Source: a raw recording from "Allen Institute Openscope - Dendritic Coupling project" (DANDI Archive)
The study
Awake head-fixed mice, free to run on a wheel, watch Gabor sequences and natural movies while a dual-beam two-photon mesoscope images two depths of visual cortex at once. It asks whether coupling between apical dendrites and somata depends on how well visual input matches predictions.

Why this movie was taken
It is one of many recordings, not chosen for what it shows and possibly uneventful. Male mouse 656228 (Cux2-CreERT2;Camk2a-tTA;Ai93, 95 days old), lateromedial visual area; GCaMP6f in layer 2/3 pyramidal neurons, brighter when calcium rises with activity. Left: nominal 40 µm, aimed at apical dendrites (may include upper somata). Right: nominal 150 µm, aimed at cell bodies. Contrast is fixed but set separately per panel; a bright cell can ghost at the same spot in the other panel. Forward movies: 'flower' 0.8-9.8 s, 'worms' 10.8-19.8 s, 'Touch of Evil' 20.8-29.8 and 30.8-39.8 s, 'worms' 40.8-49.8 s, with 1 s blanks between. Mean running speed is 0 cm/s except about 2 at 10-15 s and 3 at 42.5-45 s. Excerpt of 160 frames, 0 to 50.12 s; acquired at 9.5 Hz, 3 raw frames averaged per frame, motion-corrected and denoised by the authors, so brief events are blurred. Scale not recorded; view may be rotated or mirrored.

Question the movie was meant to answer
How does activity in the dendritic and somatic planes behave, and relate between planes, during natural movies in their habitual direction?

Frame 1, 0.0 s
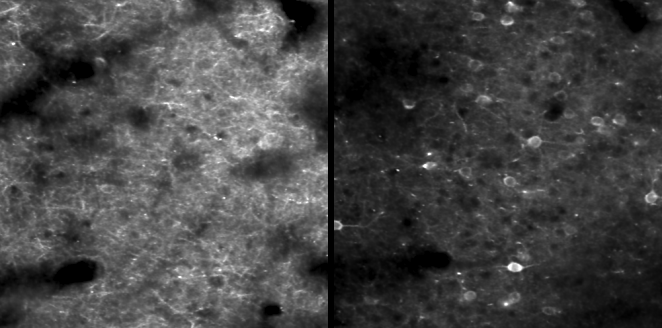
The layer 2/3 pyramidal neurons of this mouse's lateromedial visual area are being sampled at two depths, and GCaMP6f reports calcium in both. In the shallow plane, fine processes form a dense felt, as expected where apical tufts branch in layer 1 and mix with GCaMP-filled axons. A few ring-like cells suggest that some upper somata are included. In the deeper plane, cell bodies stand out as rings, because the indicator fills cytoplasm and is largely kept out of the nucleus, and some trail a dendrite. The large dark gaps are probably blood vessels, while many small ones are probably unlabelled or dim somata.

Spikes open voltage-gated calcium channels in the soma and can back-propagate into the dendrites. Tufts also receive feedback input, and their NMDA receptors and calcium channels can produce local signals. Familiar forward movies should therefore show how far the two compartments share activity, although the frame does not link particular tufts to particular somata.

The mouse is now stationary, just before the 'flower' movie. Several deep somata and short dendritic segments are bright while most cells are faint, consistent with sparse firing, but a single frame cannot separate activity from high resting calcium or strong expression.

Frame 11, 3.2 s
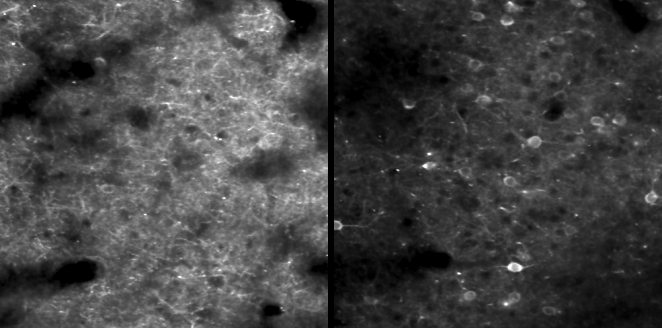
Neither compartment shows a population response as the 'flower' movie begins at 0.8 s and runs for its first 2.4 s. The same deep somata and dendritic segments stay bright, the faint rings stay faint, and the shallow felt and its few ring-like somata change little more than the flicker between neighbouring frames. The one clear exception is a short deep process that gains calcium from 2.8 s and peaks at about 3.2 s, well above its own flicker, with no visible soma joining it. A spike or burst in a cell whose body lies outside the plane, or a local dendritic event, could explain it.

The general steadiness helps with the question left open at the start. GCaMP6f signals from brief firing usually fade within about a second, so the bright somata are probably marked mainly by strong expression or high resting calcium, although sustained firing could look similar.

Dim cells need not be silent either. In this genotype, single spikes were detected only 16% of the time and pairs 24% of the time in images resampled to resemble wide-field population recordings (PMC8060029), and the averaging here blurs events further. With no paired event at the two depths, this interval cannot test coupling.

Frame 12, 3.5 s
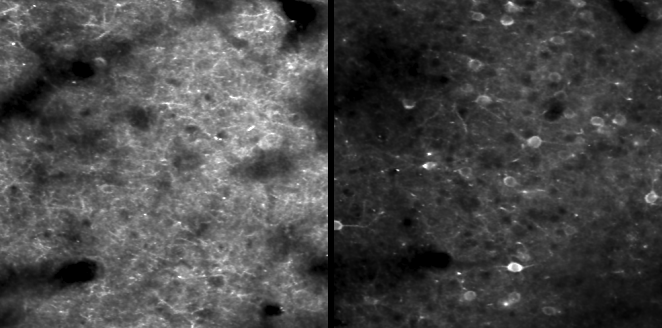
Calcium rises in many structures at once, the first population-wide event of the recording, about 2.7 s into 'flower'. Within one 0.3 s step the shallow felt brightens over most of the field, most strongly on the side that holds the large ring-like upper soma, and the deep background brightens over the same region. Summed firing in many unresolved dendrites and axons would look like this. The rise is uneven across the tissue and no lateral shift accompanies it, so it is unlikely to be only a change in illumination or a sideways brain movement, although light from one plane leaking into the other could help the two look alike. Running is reported as zero, so locomotion is not the trigger; visual drive or a change in internal state could be.

A few structures stand out above this background. A short shallow process close to the ring-like upper soma brightens sharply, as does another farther away near the edge of the felt. If they are apical dendrites, back-propagating spikes or clustered input opening NMDA or calcium channels could explain them; GCaMP-filled axons are also possible.

No deep soma has a strong transient of its own alongside, but parent cells may lie outside that plane, so this does not show uncoupling. One event also cannot establish a visual response.

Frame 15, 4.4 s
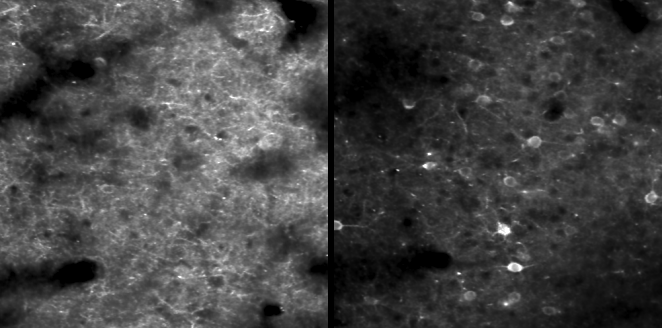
A layer 2/3 pyramidal neuron in the deeper plane has fired, probably a burst of spikes. Its soma was almost invisible through 3.8 s, lit up by 4.1 s and was brighter still at 4.4 s, so calcium was entering faster than it could be cleared. Short processes radiating from the soma, probably proximal dendrites, light up with it, as expected if spikes back-propagate and open their calcium channels. Its star shape recalls an astrocyte, but the abrupt rise and the excitatory-neuron drivers favour a pyramidal cell. The always-bright soma nearby does not change, so this is not a local population response.

The shallow process stayed bright at 3.8 s and had faded by 4.1 s, which supports a brief calcium transient. It came before the deep cell's rise, so the two are probably separate events. No shallow process clearly brightens with the deep soma, but its tuft may be out of view or too dim to see in the felt.

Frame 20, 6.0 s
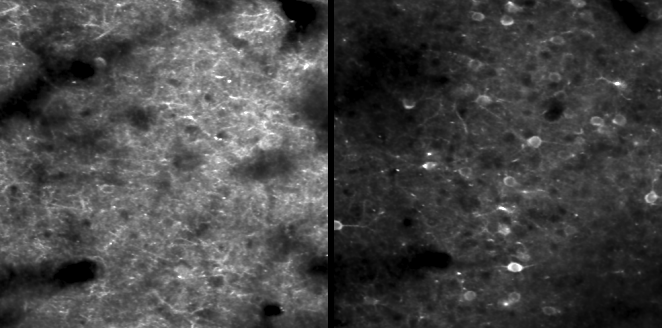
The deep neuron that fired at about 4.1 s has been clearing its calcium, with a pause. Its soma dims through 5.4 s, holds or rises slightly at 5.7 s, and at 6.0 s is still raised, at roughly 40% of its peak. The slow decline fits pumps and buffers restoring resting calcium while GCaMP6f releases what it bound, and the pause probably reflects a few more spikes.

A new bout then begins in the tuft plane. One shallow process flashes alone at 5.0 s; others light at 5.7 s, and by 6.0 s a small spot beside one of them and several separate patches have brightened too. Some may be one dendrite weaving through the plane. At 6.0 s the deep plane also gains a bright small structure with a thin process, and a short process above the recovering soma, the same one that rose briefly at about 3.2 s. That process also rose before the soma fired, and at 6.0 s it rises as the soma falls, so it probably belongs to another cell.

Shared visual drive or common input could cluster these events, and chance remains possible. No deep ring-like soma clearly joins in, and the lit spots do not overlie one another, so ghosting is unlikely but shared parentage is unproven.

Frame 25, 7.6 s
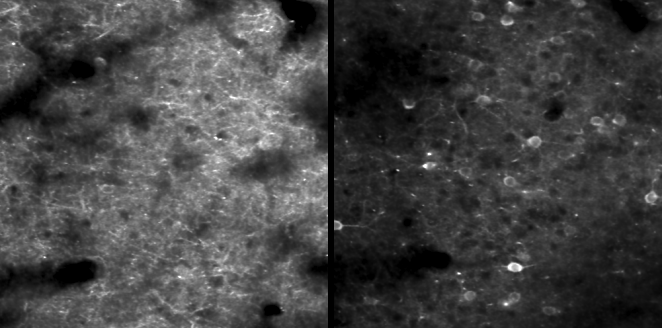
Calcium is clearing at both depths after the cluster of events at 6.0 s, though a second, smaller deep bout interrupts the return to rest. The small bright deep structure and its thin process stay lit at 6.3 s, drop sharply by 6.6 s and leave only a weak spot. The process above the recovering soma follows the same course and is almost gone by 6.9 s. This rapid fall fits a short calcium influx with fast extrusion, since thin processes have a large membrane area for their volume. The brightest shallow patches also fade by about 6.6 s. The recovering soma becomes a faint ring at 6.6 s and then sinks close to background.

From 6.9 s a small structure near one of the persistently bright deep cells gains calcium, peaks at about 7.3 s and has mostly cleared by 7.9 s, with a weaker neighbour that peaks slightly earlier. The nearby bright cell does not change with them, so these are probably separate dendrites or axons receiving a brief burst.

The parallel decline across depths after 6.0 s could reflect shared input, but GCaMP6f kinetics alone would make any near-simultaneous events fade together. No sustained response appears as 'flower' continues.

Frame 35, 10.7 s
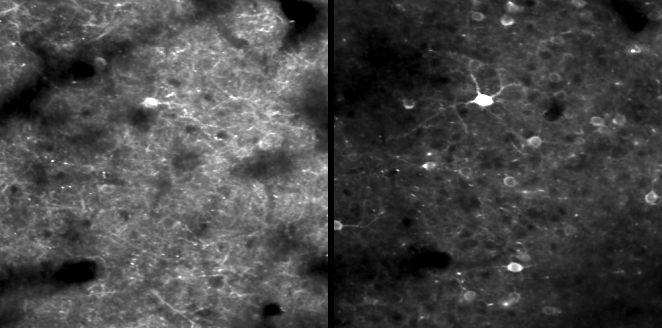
Activity runs through several cells in order as 'flower' ends, with a deep layer 2/3 neuron firing in two rounds. At 8.5 s at least five separate shallow processes light together and are fading by 9.1 s, with nothing matching at the same places below. They could be branches of one tuft crossing the plane or several cells sharing an input.

The deep soma then fires. It rests through 8.8 s, is bright at 9.1 s, peaks at 9.5 s, dips by 10.1 s, and rises again at 10.4 to 10.7 s, too bright to show its nucleus. Its proximal dendrites light in both rounds and roughly twice as strongly in the second, as expected if denser spiking back-propagates and opens more dendritic channels. Renewed spiking clearly loaded calcium before the first rise had cleared. Close neighbours stay steady, so firing is sparse.

A shallow spot over this soma tracks both rounds, including the dip, so it is probably crosstalk and not tuft activity. Between the rounds, at about 10.1 s, a few other shallow and deep structures peak, and at 10.7 s a distant deep process and some shallow processes join.

The first round falls during 'flower', about 8.3 s in, and the second in the blank, just before 'worms'. Slow running is reported only from about 10 s, so it may aid the second round but cannot have started the first.

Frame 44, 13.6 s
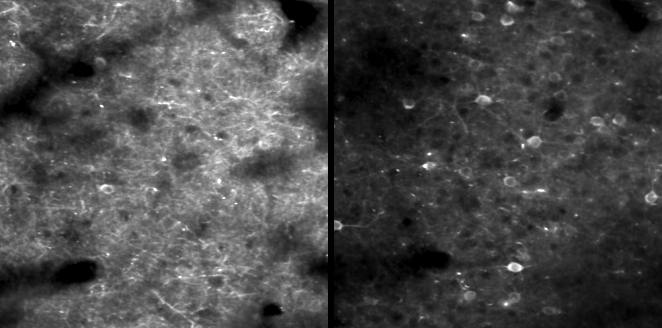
The deep neuron that fired at 10.7 s has been clearing its calcium, dendrites first. Its proximal dendrites have largely faded by 11.3 s, while the soma stays very bright until 12.0 s and shows a ring again by 12.6 s. This order fits the larger membrane area per volume of thin processes, which lets pumps empty them sooner. The overlying shallow spot fades with the soma, strengthening the crosstalk reading. A small third rise follows in the same soma at 13.6 s, probably from a few spikes.

A shallow process has a strong transient of its own. A long stretch lights along its visible length between 11.3 and 11.7 s, is brightest at 12.0 s and decays to near rest by 13.6 s. A back-propagating or regenerative dendritic spike could explain this. A small deep structure peaks with it at 11.7 s, but far away in the tissue, so nothing shows that the two belong to one cell.

A broader bout follows at 13.2 to 13.6 s: an upper soma brightens modestly in the shallow plane, as do several puncta, while in the deep plane the small structure fires again with a punctum, a short process and another process. The background felt has been raised at both depths since about 10 s and is highest here. All of this falls within 'worms' and slow running, so vision and arousal remain inseparable.

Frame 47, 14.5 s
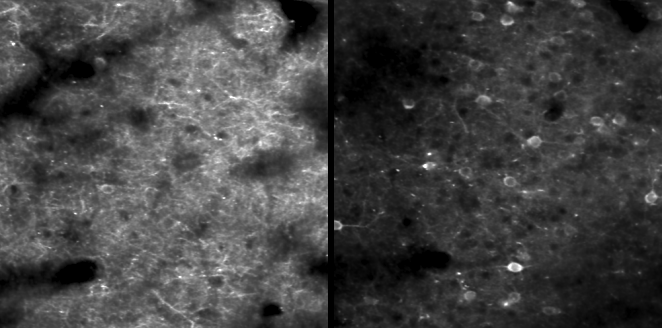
Both planes are settling after the cluster of activity around 13.2 to 13.6 s, with calcium cleared faster than new spikes or local inputs replace it. In the shallow plane, the upper soma is clearly dimmer by 13.9 s and is a faint ring by 14.2 s, while scattered puncta and a short process fade on the same schedule. No bright deep soma underlies that upper soma, so it is probably a real shallow cell and not crosstalk. In the deep plane, the punctum beside a steady soma is lost by 13.9 s and the short process by 14.2 s. The deep neuron that burst at 10.7 s, slightly reactivated at 13.6 s, dims more gradually and is near rest by 14.5 s, consistent with slower clearance from the larger compartment. The background felt is falling at both depths too.

No strong new transient begins at either depth, although 'worms' continues and slow running is reported until 15 s. Neither is therefore holding up a population response here. The shared decline is not evidence of dendrite-soma coupling, because similar clearance and GCaMP6f kinetics would also produce it.

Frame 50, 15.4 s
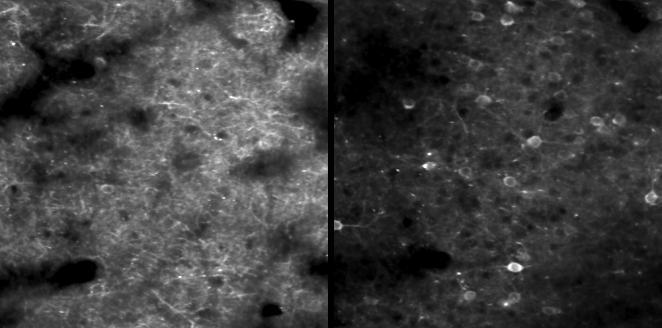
Activity falls to its lowest level so far at both depths, midway through 'worms'. No soma or process has a convincing new transient; instead the whole background dims. The shallow felt and the deep background drop together from about 13.6 s and reach their lowest point at about 15.4 s, a larger swing than the flicker earlier in the recording. Fewer active tufts and axons, and the end of firing in many cells too dim to resolve, would lower this summed signal.

Reported running ends at about 15 s, so a fall in arousal as the mouse stops could contribute, although running speed is known only in 2.5 s averages and the decline starts before the stop. No lateral shift accompanies the dimming, so sideways brain movement is not the cause, but a small movement in depth cannot be excluded.

The earlier activity ends as well: the deep neuron that was still clearing at 14.5 s reaches rest and one small shallow punctum is lost by 14.8 s. Extrusion and GCaMP6f unbinding are enough to explain this, without any new inhibition. Among the persistently bright deep somata several hardly change, again favouring strong expression or high resting calcium. With both planes quiet, this interval cannot test coupling.

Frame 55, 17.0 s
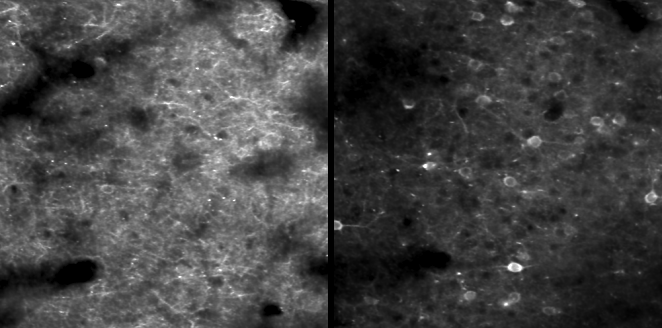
Activity begins to recover as 'worms' continues with the mouse reported stationary again. The background felt regains much of the brightness lost by 15.4 s, at both depths, by 17.0 s, so the low point was temporary and its recovery does not depend on running. Summed low-level firing in many tufts and axons could explain it. The deep neuron that burst earlier is at rest, its dark nucleus easy to make out, and the persistently bright somata and shallow upper somata show no transient of their own.

The new event is small: in the shallow plane, a few puncta lying roughly in a row brighten at 16.7 to 17.0 s, two of them well beyond their own flicker. They do not all rise on the same frame, one starting slightly before another. Boutons along a GCaMP-filled axon would look like this, as would a dendrite crossing the plane at several points or separate cells. No deep soma brightens alongside, so the interval offers no paired event for judging dendrite-soma coupling.

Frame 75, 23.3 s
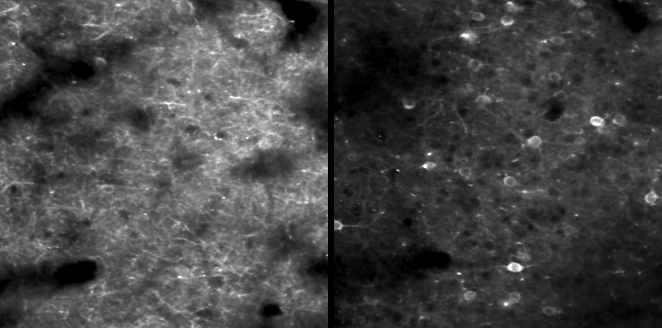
Several cells and processes take turns firing through the second half of 'worms', the blank and the start of 'Touch of Evil'. In the shallow plane a long process, set apart from most of the felt across a dark vessel-like band, lights from 17.3 s and is brightest at 17.7 s, among the strongest shallow events so far, and two short processes elsewhere flash with it. Scattered puncta then brighten at about 18.3 s and fade over a second or more. One punctum from the earlier row stays raised past 21 s. Such spots could be boutons or dendrites crossing the plane.

In the deep plane a soma at the edge of the view becomes a clear ring from 18.6 s and peaks at 20.2 s, in the blank, before fading by 21 s. Its rise starts during 'worms', so it cannot be only an offset response.

Two more deep structures then fire. The small structure that was active at 11.7 and 13.6 s rises from 23.0 s and, at 23.3 s, is intense with a thin process beside it, probably a soma caught at its edge with a dendrite. A ring-like soma far away brightens at 23.3 s while its nucleus stays visible and its close neighbour stays steady. Running is zero, so locomotion is not the cause. The felt over them shows no matching rise or ghost, and their tufts may lie elsewhere.

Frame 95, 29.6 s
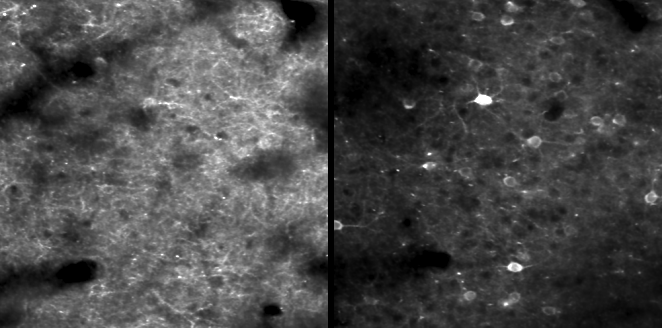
A sequence like the one at the end of 'flower' runs again near the end of 'Touch of Evil'. The same five or so shallow processes that lit at 8.5 s light at 28.7 to 29.0 s, and by 29.3 s the same deep neuron that burst from 9.1 s fires strongly, its nucleus hidden and its proximal dendrites lit. Both steps fall within about 0.3 s of their earlier positions in the movie cycle, although the film is different and the mouse is now reported stationary. Something shared by the two moments, such as the approaching end of a clip or an internal network sequence, is likelier than film content or running. Chance is possible with one repeat. A modest deep soma rise accompanies the shallow group this time but did not at 8.5 s. The spot over the strongly firing soma is again probably crosstalk.

Earlier, the two deep cells active at 23.3 s clear within about a second. Several shallow processes light from 23.6 s, peak at 24.0 s and mostly fade by about 25 s, with a small deep structure on the same schedule but elsewhere. They could be branches of one tuft or different cells sharing input. At 27.4 s the shallow process that flashed at 17.3 to 17.7 s flashes again, with no clear deep partner.

No tuft has been traced to a soma.

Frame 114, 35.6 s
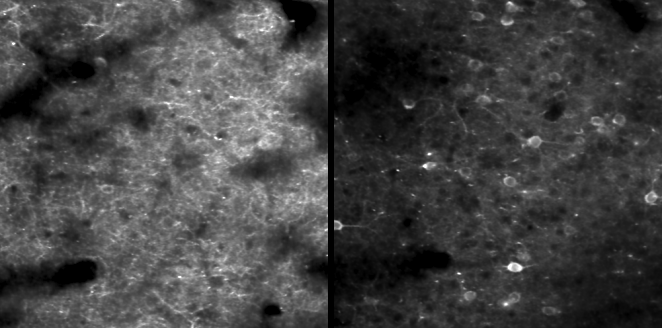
The deep neuron fires in two rounds again, as it did around 10 s. After the first round its soma dims at 29.9 s, then rises again to hide its nucleus at 30.6 s, in the blank and just before the next movie, and is near rest by 32.8 s, dendrites fading first. The dip between rounds shows that calcium was partly cleared and then reloaded by new spikes. A shallow process and a deep process peak between the rounds, and a distant deep process peaks with the second, all at places that were active in the same order at 10.1 to 10.7 s. The sequence therefore recurs at both depths about 20 s later, although shallow processes near the soma that lit at 10.7 s do not light now, so not every element follows. The spot over the soma grows and fades with it, supporting crosstalk.

The second showing of 'Touch of Evil' gives a small test of visual drive. The two deep cells active 2.2 to 2.5 s into the first showing do not repeat at 33.0 to 33.3 s. At 33.7 s, though, the felt and the deep background brighten together on one side of the field, and a deep soma with a dendrite and several deep processes rise for about one frame. The long shallow process that flashed at 12.0 s then peaks at 34.0 s. Running is zero, so this broad event is not caused by locomotion.

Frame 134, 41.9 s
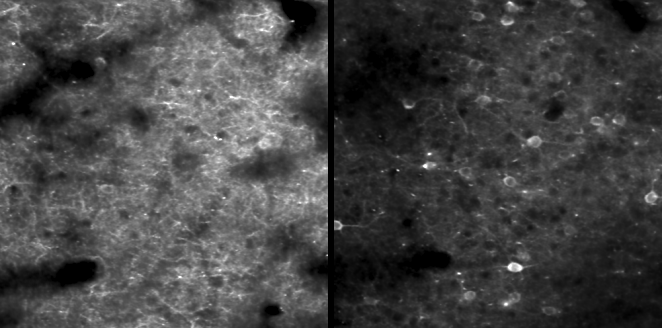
Part of the activity repeats in the second 'Touch of Evil', but its strongest part does not. The shallow process that flashed 6.6 s into the first showing flashes again at 37.2 to 37.5 s, within about 0.3 s of the same moment, more weakly. In other work on mouse visual cortex, neurons answer a repeated clip in brief episodes that are precise in time but variable in size (PMC8397750), which this resembles. The process also flashed at a similar point in 'worms', however, so it may follow the movie cycle and not this film.

The deep neuron that fired in two rounds near the end of the first showing stays at rest throughout the equivalent moments, at about 39.3 to 41.2 s. A burst of the earlier size would have stayed visible for well over a second, so its firing is not reliably tied to the end of this film. It also stays quiet at this 'worms' onset.

Instead, the deep soma at the edge of the view that fired around 20.2 s becomes a bright ring at 38.8 s, peaks at 39.1 s and again at about 40.0 s, in the blank, and fades by 41.3 s. It has thus fired around the end of two different movies, with running reported as zero. No shallow process clearly rises with it, and the felt otherwise changes little.

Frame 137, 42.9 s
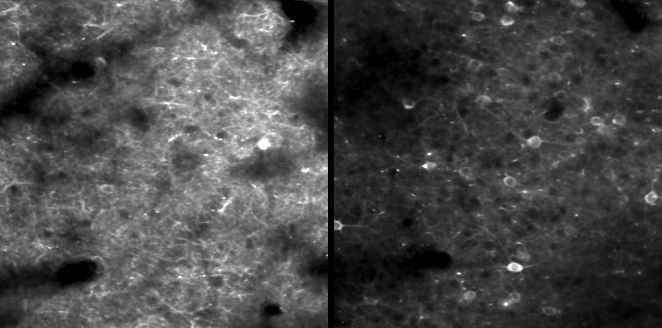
An upper layer 2/3 soma in the shallow plane has fired strongly, probably in a burst, while several shallow processes gained calcium almost together. The soma is a ring through 42.2 s, rises slightly at 42.6 s and by 42.9 s hides its nucleus, so its calcium entry far outpaces clearance. The ring-like cell touching it stays steady, so the firing is selective. No bright deep soma underlies it, so crosstalk is unlikely.

The lit processes lie apart on several sides of the soma. They could be branches of its dendrites invaded by back-propagating spikes, or tufts and axons of other cells sharing an input. The second reading gains weight because the felt also brightens, most around the upper soma, and the deep background on the same side rises with it, along with a short deep process. The small deep structure that fired at 23.3 s is just starting to rise. No ring-like deep soma clearly joins in.

The burst comes about 2 s into 'worms'. Broad rises also came 2.7 to 2.9 s into other movies, at 3.5, 13.6 and 33.7 s, twice with no running reported, so running is not required for this kind of event. The upper soma that rose at 13.2 s is a different cell, far away. Reported running begins around this time, so vision and arousal remain inseparable here.

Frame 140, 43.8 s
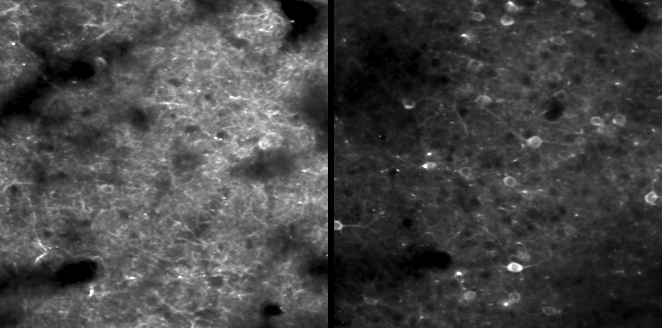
The upper soma that fired at 42.9 s is clearing its calcium. Its nucleus stays hidden at 43.2 s but shows again by 43.5 s, and by 43.8 s the cell is a ring little brighter than its steady neighbour. The scattered shallow processes have dimmed sharply by 43.2 s and mostly faded by 43.5 s, as does the short deep process. The soma's quicker recovery than the strong deep bursts suggests a shorter burst or smaller load.

Activity meanwhile passes to other structures. The small deep structure that was just rising at 42.9 s is bright at 43.2 s, with its thin process lit, peaks at 43.5 s and falls by 43.8 s. It is the one that fired at 13.6 s and 23.3 s, so it has now been active 2.5 to 2.8 s into three movies, two showings of 'worms' and one of 'Touch of Evil', though not in every movie. That hints at timing within the movie cycle more than at one film, but three events cannot prove it. Far away in the tuft plane, a forked process starts at 43.5 s and is bright at 43.8 s, when a short process nearby also lights. The two could be branches of one tuft or separate cells.

None of these sites overlie one another, so crosstalk is unlikely, and no ring-like deep soma clearly fires. 'Worms' and reported running both continue, so their effects remain inseparable.

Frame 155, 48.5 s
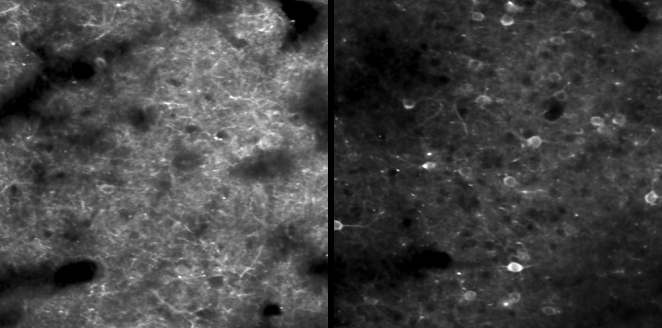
A long shallow process gains calcium after reported running stops at 45 s, so locomotion is an unlikely direct cause. It is faint at 46.0 s, slightly clearer by 47.0 s, brightest at 47.9 s and much dimmer by 48.2 to 48.5 s, while nearby processes hold steady. If it is a dendrite, back-propagating spikes or a regenerative dendritic event could explain the length lit, though an axon is possible. No deep soma clearly joins it.

The matching stretch of the first 'worms' showing contained a strong event, but in a different shallow process, at 17.3 to 17.7 s. That process stays at rest at 47.3 to 47.7 s, and this one had no clear event then, so neither shows reliable drive by 'worms'.

Earlier, the forked and short processes clear most of their calcium by 44.8 s. The upper soma nearly reaches rest at 44.1 s and then has a second, smaller rise at 45.1 s, probably a few more spikes, fading to a faint ring by about 46.7 s. A deep structure and the deep soma at the edge of the view rise at the same moment, so a small shared input could have reached both depths, although no pair is anatomically linked. The deep neuron beside the hooked process stays at rest.

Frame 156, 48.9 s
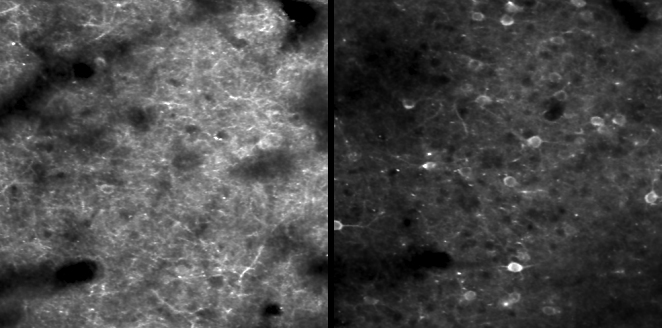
Calcium rises broadly at both depths within one 0.3 s step, about 8.1 s into 'worms'. The shallow felt brightens over nearly the whole field, one of the largest background rises of the recording, and the deep background rises with it. Many weakly active tufts, axons and cells firing together would do this. Running is reported as zero, so locomotion is not the trigger. No lateral shift accompanies it, but out-of-focus light, leakage between planes or a small movement in depth could add to it.

The shallow process last seen brightening at 47.9 s stands out against this background. It had nearly cleared, began to rise again at 48.5 s and now brightens more strongly than the first time along its whole visible length, including a short side spur. A second spike burst or dendritic event has therefore probably followed the first. The spur and the smooth, unbeaded outline favour a dendrite over an axon, though not decisively. Back-propagating spikes or a regenerative dendritic spike could fill such a length, but either would spread far too fast for these frames to show a direction.

A faint deep soma and a few small deep structures are also rising, while the persistently bright cells barely change. None lies under the process, so no parent can be named, and a visual contribution remains possible but untested.

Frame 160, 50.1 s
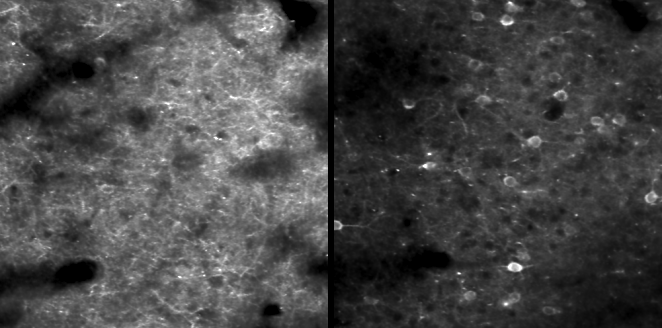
The broad rise at both depths persists at 49.2 s and fades by 49.5 s, and the long shallow process clears its second calcium load over the same interval, dimming sharply by 49.2 s to a faint outline by 49.5 to 50.1 s. The fast fall suggests a brief influx that ended at once, with pumps emptying a thin compartment.

Deep layer 2/3 neurons fire around the end of this event. The one beside the dark, probably vascular gap is weak at 48.9 s, a clear ring at 49.2 s, weaker through 49.8 s and bright again at 50.1 s, probably two short bouts of spikes. Its nucleus stays visible, suggesting a smaller load than the strong bursts. A second, fainter soma that began to rise at 48.9 s peaks with it at 49.2 s, and a third is rising at 50.1 s, while the persistently bright cells change little. The second bout falls just after the 'worms' offset at 49.8 s, but the first precedes it, so an offset response cannot be claimed.

The first soma rose as the shallow process faded and lies far from it laterally, so the two are probably separate cells reached by a shared input or state change. The shallow plane directly above it shows no matching rise. The recording ends with activity at both depths but no tuft-soma pair established.

